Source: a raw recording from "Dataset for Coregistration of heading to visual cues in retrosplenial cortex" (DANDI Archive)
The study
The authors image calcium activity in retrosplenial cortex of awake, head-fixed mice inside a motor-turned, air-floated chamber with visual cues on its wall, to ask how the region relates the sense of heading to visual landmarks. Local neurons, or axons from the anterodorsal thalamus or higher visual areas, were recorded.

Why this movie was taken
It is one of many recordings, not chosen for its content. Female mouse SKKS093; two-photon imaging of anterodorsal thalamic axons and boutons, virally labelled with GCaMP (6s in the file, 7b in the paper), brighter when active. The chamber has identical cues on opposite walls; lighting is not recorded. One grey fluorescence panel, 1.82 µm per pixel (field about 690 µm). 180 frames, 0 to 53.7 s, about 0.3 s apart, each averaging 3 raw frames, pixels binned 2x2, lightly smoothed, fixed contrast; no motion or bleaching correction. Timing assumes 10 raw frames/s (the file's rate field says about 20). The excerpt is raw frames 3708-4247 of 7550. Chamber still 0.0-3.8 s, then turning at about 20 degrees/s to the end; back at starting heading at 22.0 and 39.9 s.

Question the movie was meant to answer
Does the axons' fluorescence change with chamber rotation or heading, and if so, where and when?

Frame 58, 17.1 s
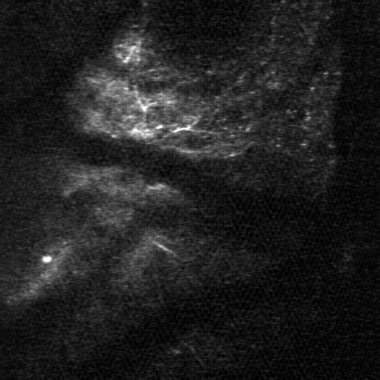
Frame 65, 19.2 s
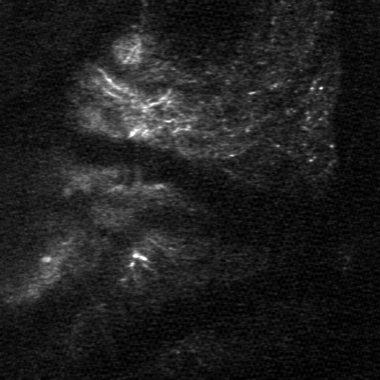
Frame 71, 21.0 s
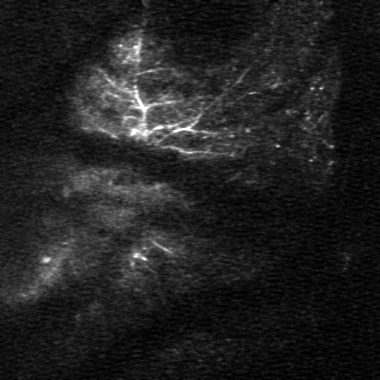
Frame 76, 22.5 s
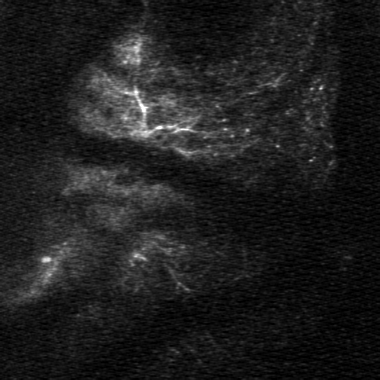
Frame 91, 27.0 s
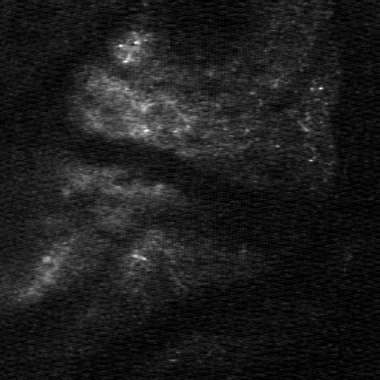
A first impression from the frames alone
A three-step firing order recurs after about 21 s rather than one 17.9 s lap, as a lagging or drifting compass would produce. Seen: the trunk lights up at 17.1 s, the two oblique axons at 18.3-19.2 s, and the trunk again at 20.7-21.0 s. The same order returns as trunk 38.1-38.4 s, oblique axons 40.2 s, trunk 41.7-42.0 s. All three steps are delayed by about 21-22 s, or roughly 60-80 degrees more than one lap. The notes judged each axon against chamber angle and called these failed repeats. A common shift would instead make them consistent with each other. Established: head-direction cells keep their relative order when the compass drifts. Inference: with the head fixed and identical cues on opposite walls, the internal heading may turn more slowly than the chamber (gain about 0.85) or slip between laps. Against it: the second trunk burst of the later group lacks the bent stretch, the fullest bursts (21.0 and 38.4 s) align better with the lap than with the shift, and the thin far-half fibre repeats at the chamber period. This is one repeat chosen after viewing.

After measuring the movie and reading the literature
Axon firing order returns late, not field-wide
In one patch of brain compass fibres, a trunk-oblique-trunk lighting order came back once, about 21 seconds later instead of after one 17.9-second turn of the chamber, but only 2 of 14 repeatedly active fibre groups elsewhere showed that interval, so a lagging internal compass is not demonstrated.

The tests that would settle this claim cannot be run here: many laps, light state and behaviour are missing. The test that could be run, on axons not used to find the pattern, came out against it.

Axons from the anterodorsal thalamus carry a compass signal. If the chamber drives it faithfully, each axon should light once per 17.9 s turn. The first reader saw a trunk, then two oblique axons, then the trunk, returning after about 21 s.

Seen: that order is real. Onsets are 16.9, 20.7, 38.0 and 41.6-42.0 s for the trunk and 18.5-18.6 and 39.9-40.1 s for the oblique axons. Five of eight traces share 20.9-21.5 s, probably two or three independent axons, once. Motion, focus, repeated frames and averaging do not explain it; the short excerpt limits it to one repeat.

Not supported: a lagging compass should shift every axon alike. In the same branching set, the bent stretch and right fork recur after 15.1-15.4 and then 17.2-17.3 s. The fullest trunk bursts are 17.2-17.3 s apart and look more alike (r 0.69) than those 21 s apart (0.57-0.58). Outside the chosen territory, 2 of 14 multi-event groups have a 21.3 s interval and 3 of 14 have a lap interval. In a test of whether axons predict their own later activity better than others do, held-out axons gave z 0.7-1.6 at 21.3 s and 1.1-2.6 at one lap, the lap being higher in 6 of 6 settings. Letting the slip act only around 16-22 s did not help (z -0.8).

On the other side, 21.3 s is the best field-wide lag in all three splits (family-wise p 0.054-0.48), and it wins inside the territory where it was chosen (z 2.4-3.2), which is circular. Field-wide, lap locking is not significant either, so the clip cannot decide between them firmly.

In the other movies, 0 of 4 usable ones show a significant shared lag; a fifth moves too much.

I favour a few multi-axon bursts paired after viewing. Lap-locked tuning with variable bursts, overlapping axons and a varying slip remain possible. What causes the bursts is untested, and percentages are judgement.

Drift without visual anchoring is established, and the source paper says so. The nearest paper opened, PMC9770022, reports a lag of about 2% in rat thalamic cells during head-fixed rotation. A 15% lag in thalamic axons was not found in five searches or the passages read; it remains a possibility that this clip does not show.

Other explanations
1. Lap-locked heading tuning with extra or variable bursts, about 20%. For: fullest trunk bursts 17.2-17.3 s apart and most alike among trunk bursts of different laps (r 0.69, against 0.58 and 0.57 for the pairs 21 s apart); held-out axons favour 17.9 s over 21.3 s in 6 of 6 settings. Against: field-wide the lap lag is not significant (p 0.20-0.34); oblique onset moved from heading -77 to -8 degrees; the trunk fires twice within 4 s (-108 and -33 degrees), which one unimodal axon should not do.
2. One common heading offset or under-rotating compass (gain about 0.85), about 10%. For: tight agreement in 5 of 8 traces; drift without anchoring is established; the clip starts at a rest period, when lights could be switched. Against: 2 of 14 held-out groups; bent stretch and right fork at 15.1-15.4 then 17.2-17.3 s; windowed test negative in held-out axons. A slip varying in time cannot be fitted with one repeat.
3. Overlapping axons in the trunk, so 'the same step' is not the same cell. It can combine with the others. For: different side branches light with each burst. Not separable at 1.82 µm per pixel.
4. Arousal, movement or another shared drive. Plausible for 41-42 s; no behaviour record, untestable.
5. Motion, focus jump, repeated frames or averaging: disfavoured.

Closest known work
Nearest: PMC9770022 (opened). Rat ADN head-direction cells during head-fixed passive rotation shift later over the first six turns, underestimating about 3.5-5 deg/s (about 2% if the speed was 195 deg/s), in dark and light. Same: a lagging compass in ADN. Differs: the rats themselves were turned, many laps per cell, smaller effect, absent when animals could actively locomote (this mouse walks).
PMC10060160 (opened): calcium imaging of mouse ADN populations; drift in darkness, resets and persistent rotation of the decoded heading. Differs: moving cue, decoded offsets, not axons.
PMC10932540 (opened): correlated drift of ADN and retrosplenial heading in darkness. Differs: tetrodes, no forced chamber rotation.
PMC10082791 (source, opened): averaged ADN axon tuning, no lag.
Left as new: only a possible, undemonstrated larger lag in ADN axons when the chamber, not the head, turns.

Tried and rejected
Could not be run: autocorrelation over the 7550-frame recording, comparison by light state or single-cue session, any behaviour comparison, and a fit of one time-varying offset (one repeat only).
Pixel recurrence: broad maximum at 21.0 s, but the strongest match is from 20.7 s at lag 17.4 s (r 0.40). NMF: time snapshots and an invalid rolling null, discarded. Interval counts against random event times: 8 pairs at 20.6-21.2 s against a 95% maximum of 9; rec_16005586 had 15 pairs at 24.2 s against 13 and rec_16005583 10 at 20.0 s against 10, but this null ignores shared bursts and neither survives the identity shuffle. Whole-clip permutation: biased negative, replaced by the split-half test. Windowed slip test: inside territory best 21.0 s, z 2.0, family-wise p 0.18; held-out best 17.4 s, z 0.7, p 0.71. trunk_up and arch traces gave no usable peaks. Group counts depend on event thresholds: checks segment somewhat differently. Light state: with 125 s blocks this clip could begin a fourth, possibly dark block; inference only.

